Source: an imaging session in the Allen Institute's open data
# A busy motor cortex neuron keeps earning water without bursting more often

For nineteen minutes, one neuron in a mouse's motor cortex was in charge of the mouse's water supply. When the cell fired, a drinking spout moved towards the mouth. The job was easy at first, and it was made harder five times, until the cell needed 21 times as much activity to move the spout at a given speed. The mouse still collected 93 of 100 rewards.

The obvious explanation is that the neuron learned to fire more, but its output did not grow with the demand. It produced about 20 bursts a minute before the task, at each level of difficulty, and afterwards. Trials simply took longer, and the cell's ordinary bursting was enough to win most of them. The task did change when those bursts came. They became more likely as a trial opened and, for most of the session, rarer once water arrived. The surrounding cortex followed the same schedule.

## The circuit and the experiment

Layer 2/3 of primary motor cortex is a sheet of interconnected excitatory neurons under local inhibitory control. It combines input from sensory cortex, frontal cortex and thalamus, and passes the result to the deeper neurons that command movement. A brain-computer interface is a useful probe of this circuit because the experimenter decides exactly which cell matters. In published work with this task, mice typically improved within tens of trials. The chosen cell, called the conditioned neuron, roughly doubled its response by trial 40 while most neighbours changed little (Daie and colleagues, 2026, bioRxiv preprint).

This session comes from a head-fixed, four-month-old female whose excitatory neurons made the calcium indicator jGCaMP8s, which brightens when a cell fires. One plane, 155 micrometres deep, was imaged 58 times a second during the task and during four minutes of rest on either side. Cells had been stimulated with light until six minutes before the first rest, and her previous training is not recorded. Besides the conditioned neuron, 73 cells gave usable signals, though some may be dendrites or mixtures. They are the active minority of the field, and the fractions below apply only to them. Activity is given as a percentage rise above a cell's own baseline brightness.

Each trial opened with withdrawal of the spout and a tone. The conditioned neuron then had ten seconds to bring the spout back, at a speed proportional to its brightness above a fixed threshold, up to a limit. A lick released the water, and the mouse typically drank for 3.4 seconds. From trial 78 the drop was larger, because the valve stayed open 25% longer. After a reward, the next trial could not begin until the neuron had been quiet for half a second. The cell's signal and the speed rule reproduce the length of each trial with a median error of 0.06 seconds, so this cell really was in control.

## The conditioned neuron's output did not rise with demand

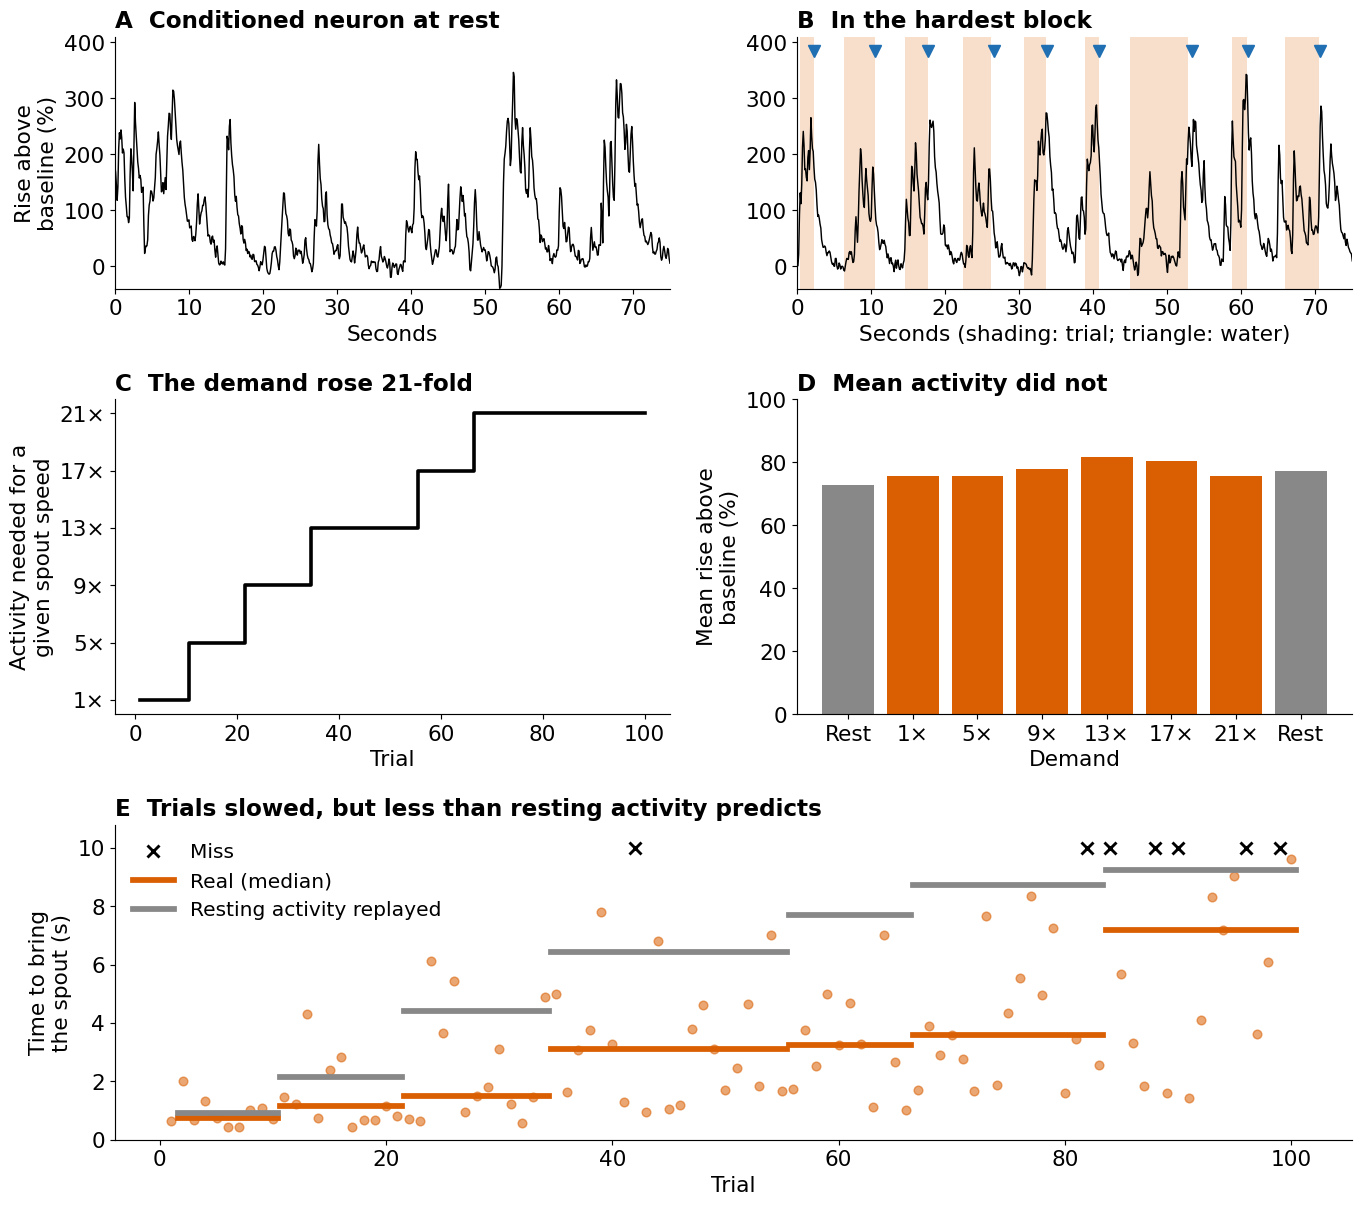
The neuron was already busy at rest, with 20.5 bursts a minute, counting a burst as an abrupt rise of at least half its baseline brightness (panel A). Across the six levels of difficulty it produced between 19 and 24 bursts a minute, and in the final rest 19. Its mean signal was 73% above baseline before the task, between 76% and 82% at each level, and 77% afterwards (panel D). Its highest peaks were about 300% in all three periods.

The extra demand was therefore paid for in time. The median trial, counting a miss as ten seconds, took 0.7 seconds at the easiest level and 4.7 at the hardest. The largest signal reached before each reward did grow, from about 170% to 270%, which could pass for learning. But longer, harder trials are bound to contain more of a cell's big bursts. Firing in the first second of the trial, a fairer comparison, did not grow at all.

There was plenty of slack to use. At the easiest level an ordinary burst overshot the speed limit, so the activity actually spent on a trial rose only about sixfold. Most early firing also fell between trials, where it held up the next one. Trials filled 5% of the time at first and 56% at the end, as the wait for quiet shrank from 19 seconds to 0.7, at least partly because the cell's baseline sank below the threshold.

The comparison with rest is less certain than the lack of a trend. The baseline dimmed by 19% between the two rests. If the task baseline is inferred from those rests, or from the dimming of other cells, mean task activity comes out a third or more above resting activity, though still without rising with demand. The indicator may also compress the largest bursts and so hide extra spikes.

Why did this cell not strengthen as others have? Perhaps it hardly needed to. The first 41 trials were all rewarded, and it already responded to trial start, whereas Daie and colleagues chose cells in which that response was weak. A cell that is active about half the time may also have little room to grow. The session cannot separate these possibilities.

## The task moved its bursts into the trial and out of the drink

A busy neuron will earn water by accident. Its resting activity, replayed through the same rules, shows roughly how much: it would have won about three quarters of trials, in a median of about 5 seconds. The real neuron won 93%, in 2.8 seconds (panel E above). None of 300 replays of those eight minutes of rest did as well.

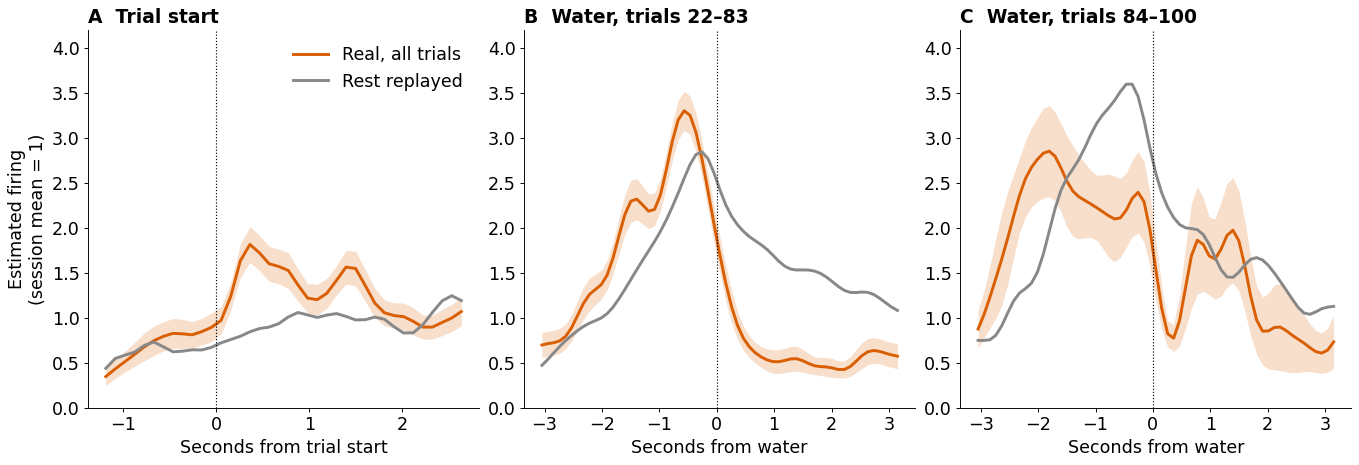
The replay also exposes an illusion. Firing, estimated from the calcium signal, climbs to about three times its average just before water arrives, and this looks like a purposeful push. Resting activity produces nearly the same climb (panel B, grey), because a burst is what ends a trial. The peak before reward is therefore weak evidence of intent.

Two other features are real. First, the opening of a trial recruited the cell. A burst began within 0.6 seconds of the start on 44 of 99 trials, against 18 in the same interval just before. Over the first second, firing was 1.5 times the session average, where the replay gave 0.9 (panel A). This response was not acquired during the session, since it appeared on 14 of the first 20 trials examined and on about 40% of later ones.

Second, the cell fell quiet during the drink. In trials 22 to 83, firing between 0.5 and 2.2 seconds after reward was half the average, against 1.6 times the average in the replay (panel B). The dip was weaker in the first 21 trials, at 0.8. Within the task, large bursts that brought water were followed by half as much firing as those that did not. Simple fatigue after a burst is thus an unlikely cause of the silence.

Yet this timing earned little water. When the cell's own task activity was replayed at the wrong times, it still won 91% of trials, in a median of 3.5 seconds. Correct alignment added only a little speed (p = 0.03). Most of the advantage over rest seems to have come from more evenly spaced bursts, with fewer long silences. A plausible mechanism is an input that favours firing at trial onset and is withdrawn, or opposed by inhibition, during drinking. Such an input could pace a spontaneously bursting cell without any change in its synapses that day.

## The timing frayed in the last 17 trials

The hardest setting lasted 34 trials. In its first half the neuron won 16 of 17, and the median trial took 3.6 seconds. In its second half it won 12 of 17, and the median was 7.2 seconds. The slowing alone is marginal (p = 0.07), but the cell's pattern changed with it. Firing just after reward rose from 0.4 to 1.6 times the average (p = 0.007), which is what resting activity would have produced (panel C). Mean activity barely moved. The cell was still bursting, but often while the mouse was already drinking.

Dimming explains only part of this. Fading the earlier trials by the measured 7% lengthens them to 4.7 seconds and adds no misses. Nor had the mouse given up on water, since she still licked about a tenth of a second after the spout arrived. The input holding the cell to the task may have weakened with satiety or fatigue. But six of the seven misses came after the drop was enlarged, so the new reward is also a candidate. The division into halves was chosen after seeing the data, so this finding is tentative.

## The field brightens for the trial and dims for the drink

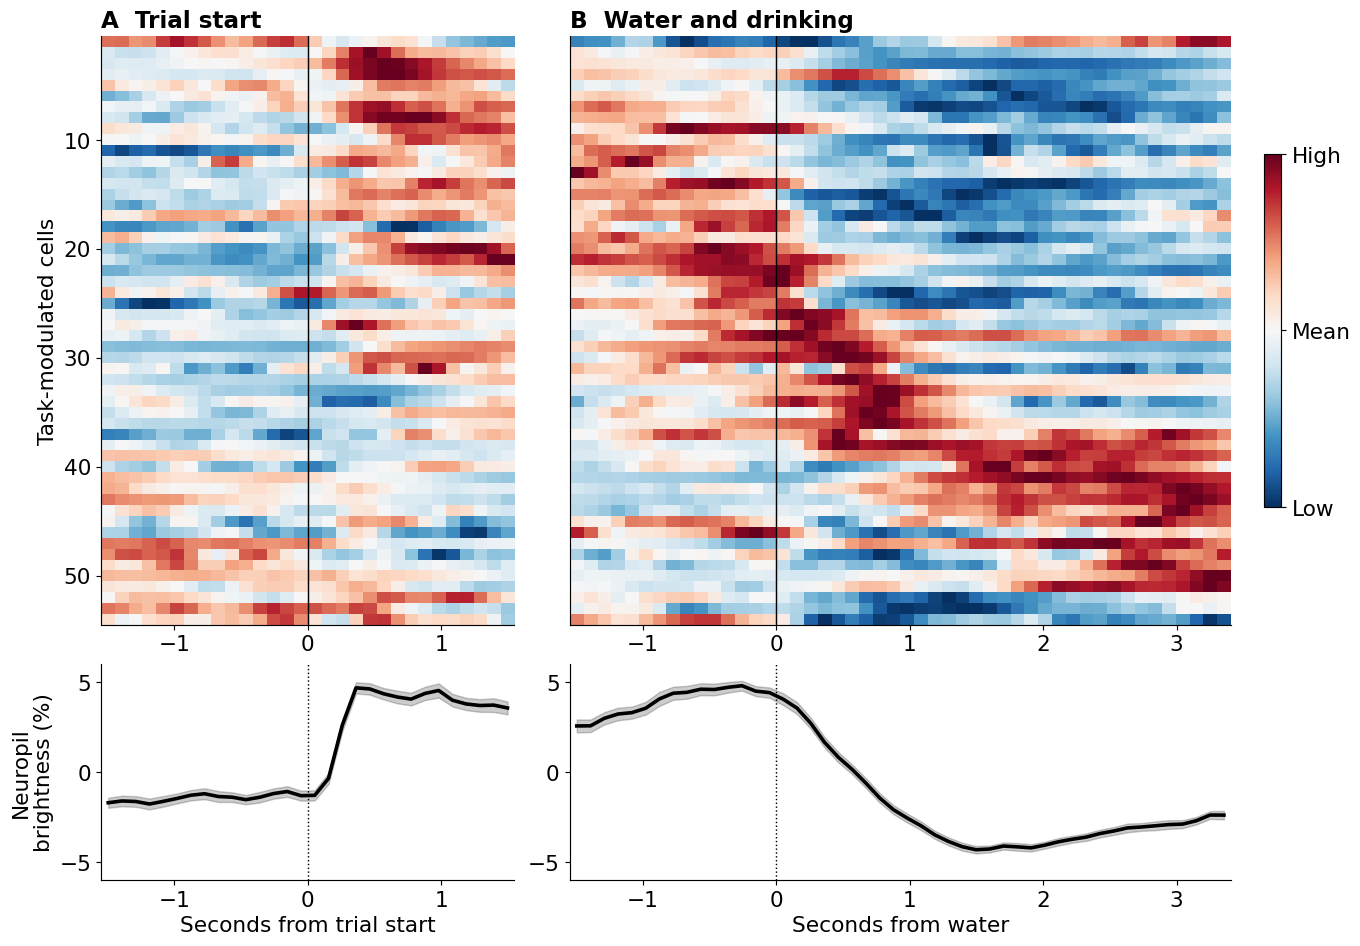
The neuropil, the mesh of axons and dendrites between cell bodies, gives a pooled view of local activity and incoming signals. It brightened by about 6% at the start of virtually every trial, getting halfway there in about 0.2 seconds. It stayed raised until water came. It then fell by about 9%, reaching its lowest point 1.5 seconds into the drink. The fall occurred after all 92 rewards examined, and drinking was dimmer than the trial in more than 99% of the patches measured. This piece of motor cortex was dimmest while the tongue was working at six or seven licks a second.

Individual cells divided. Of the 73 neighbours, 28 were dimmer during drinking than during the trial, and 16 were brighter. Neuropil light contaminates the signals of cells, and removing everything they shared with it left 9 of the suppressed cells and 14 of the excited ones. That also removes real shared activity, so the number of truly suppressed cells is uncertain, while about a dozen clearly prefer drinking.

Could licking simply have moved the brain out of focus? Nine bouts of licking without water began with a brightening. One second in, they had dimmed the field by only 1%, against 7% for rewarded bouts. They were shorter and started from a lower level, so the comparison is imperfect, but it argues against a purely mechanical cause. The region may instead take part in something the mouse does while the spout is away, such as a posture or a limb or whisker movement, which stops when she drinks. Changes in arousal or blood flow could also contribute.

## Neighbours fire in a repeating order but say little about the conditioned neuron

In all, 54 of the 73 neighbours (74%) followed some part of the task more closely than time-shifted copies of their own activity did, and a similar share did so with the shared neuropil signal removed. They formed a repeating sequence, shown above with the order taken from one half of the trials and the activity from the other. Sixteen cells were excited at trial start. Measured against the reward, 20 cells peaked before water, 14 within the first 1.2 seconds of drinking, 14 between 2 and 3.6 seconds as the drink wound down, and 6 later still. A cell's peak time typically differed by only 0.36 seconds between alternate trials, against 1.9 seconds between cells paired at random.

The sequence probably reflects successive stages of behaviour, each with its own inputs: noticing the withdrawal, working, making contact, drinking and stopping. It need not be a chain in which one group of cells excites the next.

The conditioned neuron was only loosely tied to it. Its median correlation with a neighbour was 0.02 and the largest about 0.2. All 73 together predicted just 7% of its variation in held-out stretches of the recording. That is ordinary for this field, although the most predictable cells reached about 40%. Its bursts between trials came with a neuropil change of under 0.5%, so they were not surges of the whole field. Shared input seems to set the odds of a burst, while its exact moment depends on the cell itself or on partners that were not visible here.

## One cell fills the wait between drink and trial

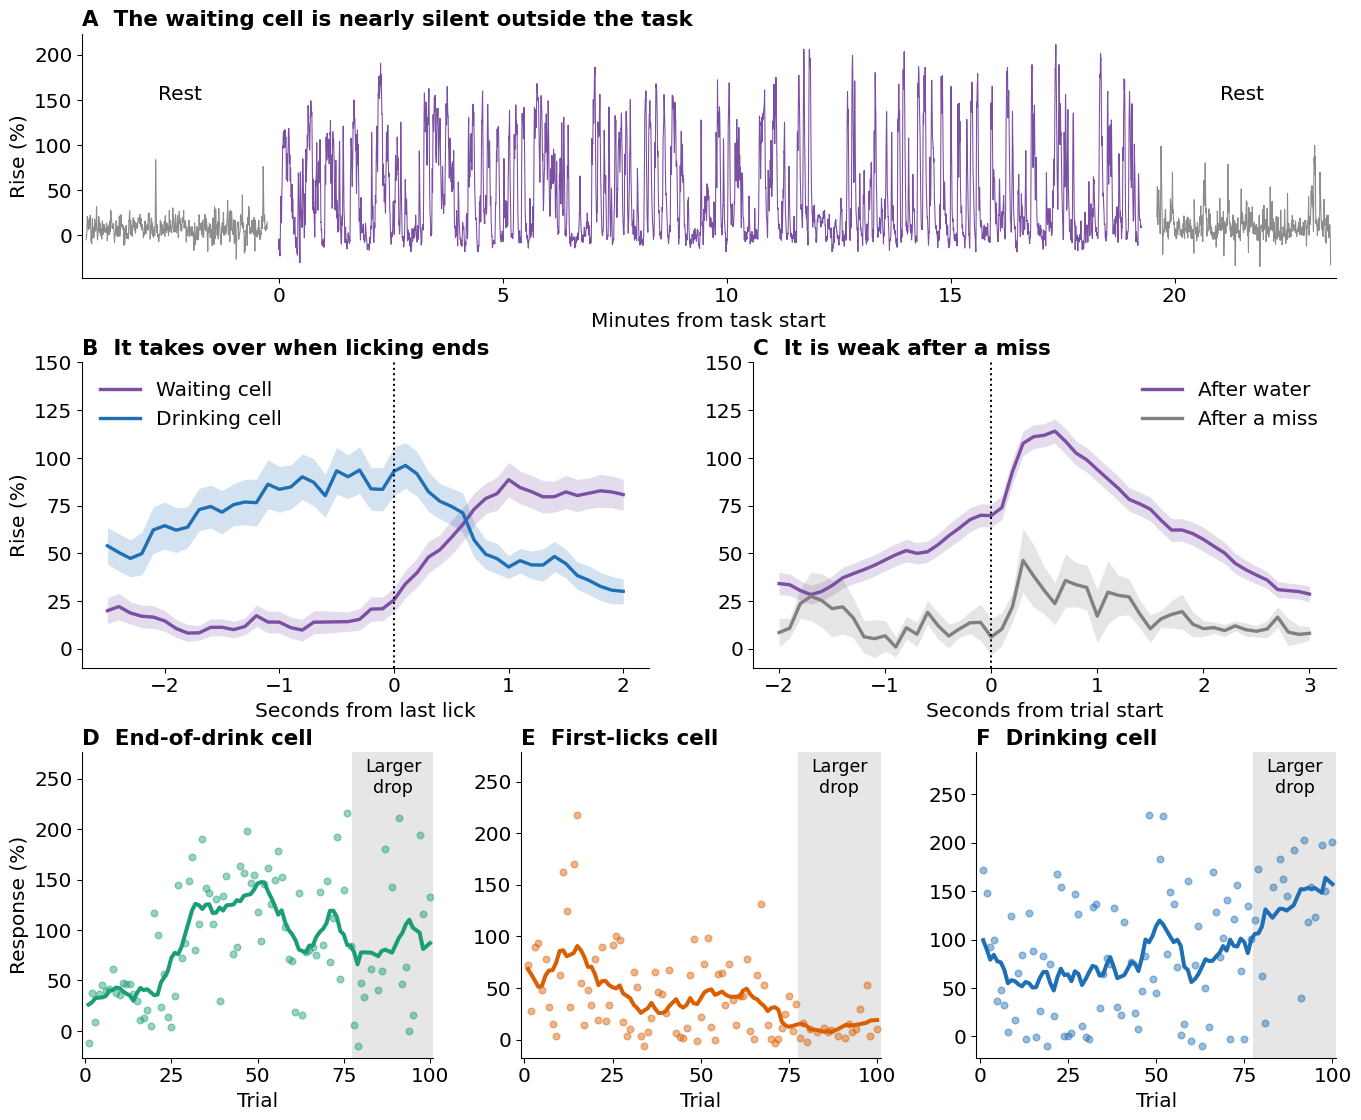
The most striking cell in the field had no control over the spout. It was active for 1% of the first rest, 45% of the task and 5% of the final rest (panel A). Five cells were at least five times as active in the task as in either rest, and this was the busiest of them.

It stayed almost silent while the mouse drank, then switched on a median of 0.4 seconds after the last lick, as a drinking cell was fading (panel B). It did so in 36 of 39 long pauses. Longer drinks delayed its onset (rank correlation 0.62), so it followed the end of licking more than a fixed clock started by the reward. Its signal averaged about 80% above baseline through the wait and peaked just after the next trial opened. In long trials it then fell below 30%, even though water had not yet come.

After the seven misses its signal at trial start was 30%, compared with 117% after rewards late in the session, when most misses occurred (p = 0.005; panel C shows all trials).

Cells active before the trial are of special interest, because Daie and colleagues found that learning-related changes in connectivity concentrate in such preparatory neurons. Yet this cell's activity did not predict how fast the coming trial would go (correlation −0.03), and neither did that of any other neighbour. There is also a plainer reading. After a reward the spout stays by the mouth, and after a miss it is out of reach. The cell may signal that the spout is close but not being licked, through touch or a held posture. That would explain the waiting activity and the effect of a miss without any memory of the outcome.

The length of one trial did not predict the next (correlation −0.11, allowing for difficulty and time in the session). Trials after a miss were somewhat fast, but a head start explains this without renewed effort. No quiet period was required after a miss, and five times out of seven the conditioned neuron was already active as the next trial opened.

## Some drinking cells changed within the session

Three cells, picked out as striking examples, altered their responses to water. One that fired at the end of each drink came on abruptly around trial 26, its response rising from about 35% to 120% and becoming erratic late in the session (panel D). It appeared at about the time the mouse shortened her drinks, from a median of 4.5 seconds to 3.3. A cell that answered the first licks faded from 70% in the first twenty trials to 14% in the last twenty, and had already halved before the drop was enlarged (panel E). A cell active throughout drinking doubled over the same span, from 66% to 146% (panel F). Most of that rise came after the drop grew, since it averaged only 80% in the twenty trials before.

The last two changed in opposite directions while their baselines each moved by less than 10%, so general fading of the image cannot explain both. A small shift of focus is harder to exclude. Once time in the session was allowed for, none of the three tracked how long the mouse had worked for a particular drop, which argues against a signal of effort.

In other work, motor cortex pyramidal cells lost their responses to reward as it became familiar over days of conditioning, while some inhibitory types responded more reliably (Lee and colleagues, 2022, eLife). The fading cell may be a fast version of that habituation. The other two may follow the manner of drinking, thirst or the size of the drop.

## What this session adds

In this one mouse, a high success rate under rising demand needed no detectable growth in the rewarded neuron's output from one level to the next. Spontaneous bursting and longer trials could have supplied most of the rewards. The bursts were also paced by a cycle of working, drinking and waiting that was shared by most active neighbours, and the response to trial start was there from the outset. Body movements other than licking were not available, so the cycle may well be the cortical trace of a physical routine. Whether the mouse had learned that routine on earlier days, and whether it drove the neuron, remain open.

